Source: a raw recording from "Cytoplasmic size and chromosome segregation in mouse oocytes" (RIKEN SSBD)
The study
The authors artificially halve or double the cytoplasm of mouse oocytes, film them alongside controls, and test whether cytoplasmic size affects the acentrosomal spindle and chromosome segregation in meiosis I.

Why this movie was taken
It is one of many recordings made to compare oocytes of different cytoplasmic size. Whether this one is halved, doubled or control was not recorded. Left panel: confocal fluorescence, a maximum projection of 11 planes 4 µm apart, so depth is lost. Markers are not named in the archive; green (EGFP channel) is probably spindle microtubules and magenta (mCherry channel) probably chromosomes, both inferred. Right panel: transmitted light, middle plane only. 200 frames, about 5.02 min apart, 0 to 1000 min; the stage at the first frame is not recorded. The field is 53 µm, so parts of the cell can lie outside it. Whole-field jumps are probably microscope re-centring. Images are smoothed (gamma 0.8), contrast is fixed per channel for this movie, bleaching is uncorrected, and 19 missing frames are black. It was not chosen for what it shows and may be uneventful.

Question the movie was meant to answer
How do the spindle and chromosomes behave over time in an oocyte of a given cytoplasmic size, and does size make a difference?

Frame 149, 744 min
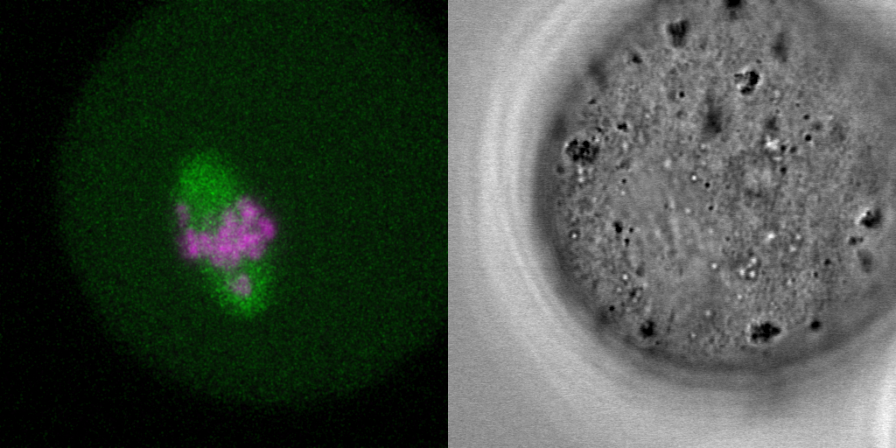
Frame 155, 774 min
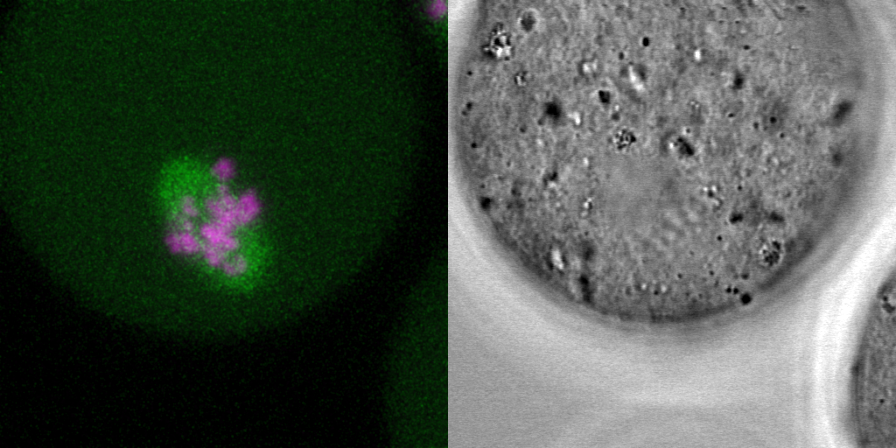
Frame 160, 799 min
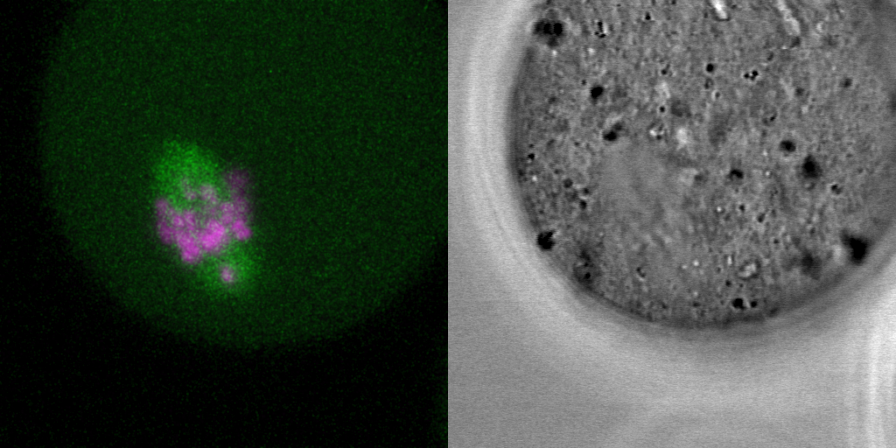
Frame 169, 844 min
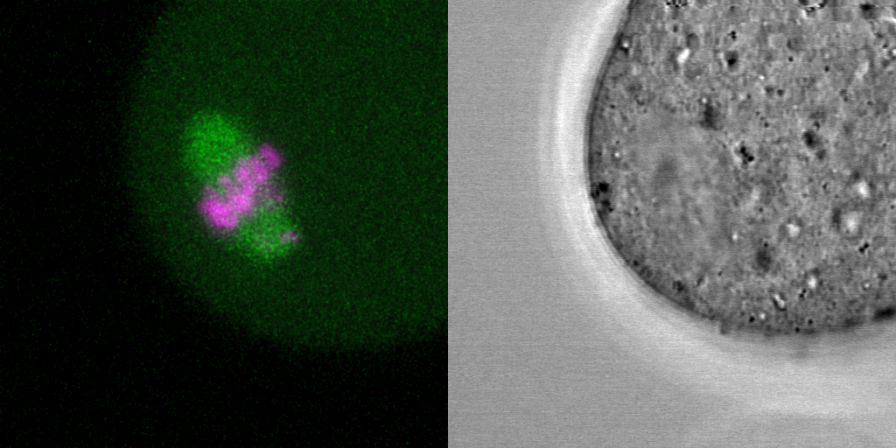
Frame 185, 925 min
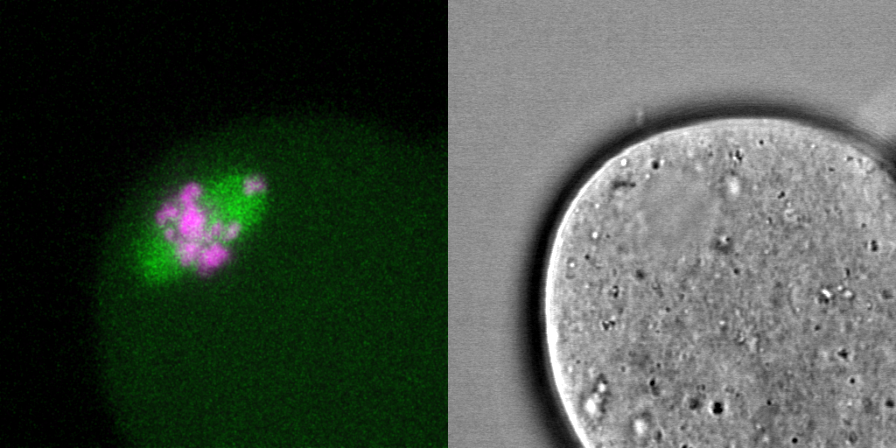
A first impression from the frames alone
One chromosome body stays pole-side for more than four hours of meiosis II while most others form a plate. Seen: from about 734 min a body lies 6-9 µm from the main chromosome group toward one end. It is clear at 744, 799, 844-854, 925 and 970 min and lost in foreshortened views such as 824 and 869-884 min. Its look varies: small at 844 min, broader and perhaps double at 854 min. Known: a dyad attached to both poles normally congresses, and a single chromatid cannot be bioriented normally. Inference: it may be a dyad with both kinetochores on one pole, an unattached dyad, or a single chromatid or prematurely separated sisters from a meiosis I error. Emi2 arrest would let such an error persist and reach fertilization uncorrected. Continuous identity through the end-on views is not proven.

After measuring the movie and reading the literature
Off-plate egg chromosome switches spindle ends, not one stayer
In one filmed mouse egg at least one chromosome body was repeatedly out of line for over four hours after the first division, but it was not parked at one end: strays lay toward the smaller spindle end first and toward the larger end later.

What cannot be tested comes first. There is no kinetochore label, no depth and no way to identify single chromosomes, and the one comparable movie could not be scored by the same measure. The cause, and whether size matters, are open.

In this one egg, from frame 147, a chromosome body stands clear of the meiosis II plate, 5-8 µm toward one spindle end. It is real: it recurs over many frames, lies in the spindle, and exceeds the 1.9 ± 0.6 µm maximum reported for normal metaphase II.

The claim that one body stays at one end is not supported. Following the axis, peaks lie toward the first end in 21 of 24 readable frames 147-172, and in 0 of 26 after that; they lie toward the opposite end in 22 of 22 frames 178-200. The first end's half is the smaller one in 26 of 26 frames before and 24 of 24 after the change. The weak point is the turn at 174-178: the spindle is foreshortened, turns up to 42° per frame, and frame 175 is missing. Pole width and brightness did not label the ends reliably. At 180-184 there are two strays, one of which rejoins the plate mass. Either one chromosome crossed, or several took turns.

Whether the strays are dyads is undecided. Against total signal they measure about 0.85-0.94 of a dyad, but against peripheral plate pieces only 0.6-0.9, with lower single values. Overlap in the projection inflates the first figure; merged chromosomes lower the second. I lean to dyads for their two-lobed shape, at 55%, and leave 30% for chromatids, which are known to oscillate between poles in Sycp3-null eggs.

Could processing have made it? A maximum projection can hide a distance along the axis in an end-on view but cannot create one in a side view; it can make bodies at different depths look like one group, and it spoils photometry. Smoothing can merge two bodies. Missing frames 148, 150, 175 and 193 break continuity.

An apparently enlarged egg, L25, kept a compact plate for about 4.5 h by eye, with a slight outlier at one frame. That is one egg; this egg's own treatment is unrecorded.

Loss of alignment in metaphase II arrest is known under Aurora or haspin inhibition and for single chromatids (PMC11442388), and pole visits are normal in prometaphase II (PMC6680117). What remains is one more instance, without a recorded perturbation, lasting to the end of the movie, 4.4 h. The source paper's text was not available. The original planes with labelled kinetochores would settle identity and attachment.

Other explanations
1. Single chromatids or separated sisters moving between poles, as in Sycp3-null eggs (PMC11442388): about 30%. For: pole switching; 0.6-0.9 of peripheral pieces; total/20 fractions are inflated because projection underestimates the plate; two bodies could be sisters. Against: most values exceed the 0.5 expected; two-lobed 3.3-4.1 µm shape.
2. One persistent syntelic or unattached dyad at one pole: about 7%. Against: 0 of 26 frames toward the first end after 172. It would need a spindle flip hidden around missing frame 175 plus a matching exchange of half size.
3. One body crossing the plate plus a transient second: compatible with the best account or rival 1; not separable.
4. Light, overexpression or culture over 16 h: may contribute to any of these, about 30% as a contributor; not testable here.
5. Display artefact: about 3%. See full report.

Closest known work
Nearest: PMC11442388 (opened). Same: live H2B-mCherry mouse eggs; alignment lost during metaphase II arrest; single chromatids oscillate between poles; whole chromosomes leave the plate after haspin inhibition. Differs: mutant or inhibitor, labelled centromeres. 
PMC6680117 (opened). Same: chromosomes visit poles in prometaphase II and then wobble before aligning; congression takes 70 ± 20 min; maximum distance from the equator at metaphase 1.9 ± 0.6 µm. Differs: there alignment becomes stable. 
Left as new: only one egg with no recorded drug or mutation (treatment of this egg is not recorded) in which strays persist for at least 4.4 h and change ends. 
PMC7253481, PMC12457643, PMC2664963: not opened, abstracts only; not this behaviour.

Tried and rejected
Spindle angle relative to the cell centre: not constant, so cell rolling could not be used to name the ends. Pole width and brightness: too variable; summed green on each side of the plate was consistent, though in 147-172 strays pull the plate median toward the small half and so help that result, while in 178-200 they act against it. Counting 20 dyads: only 9-18 pieces separate. Body photometry: gives both near-dyad and lower values, so dyad v chromatid is undecided. Link to an error in meiosis I: a misaligned bivalent at frames 96-98, but no lagging chromosome seen, so not shown.

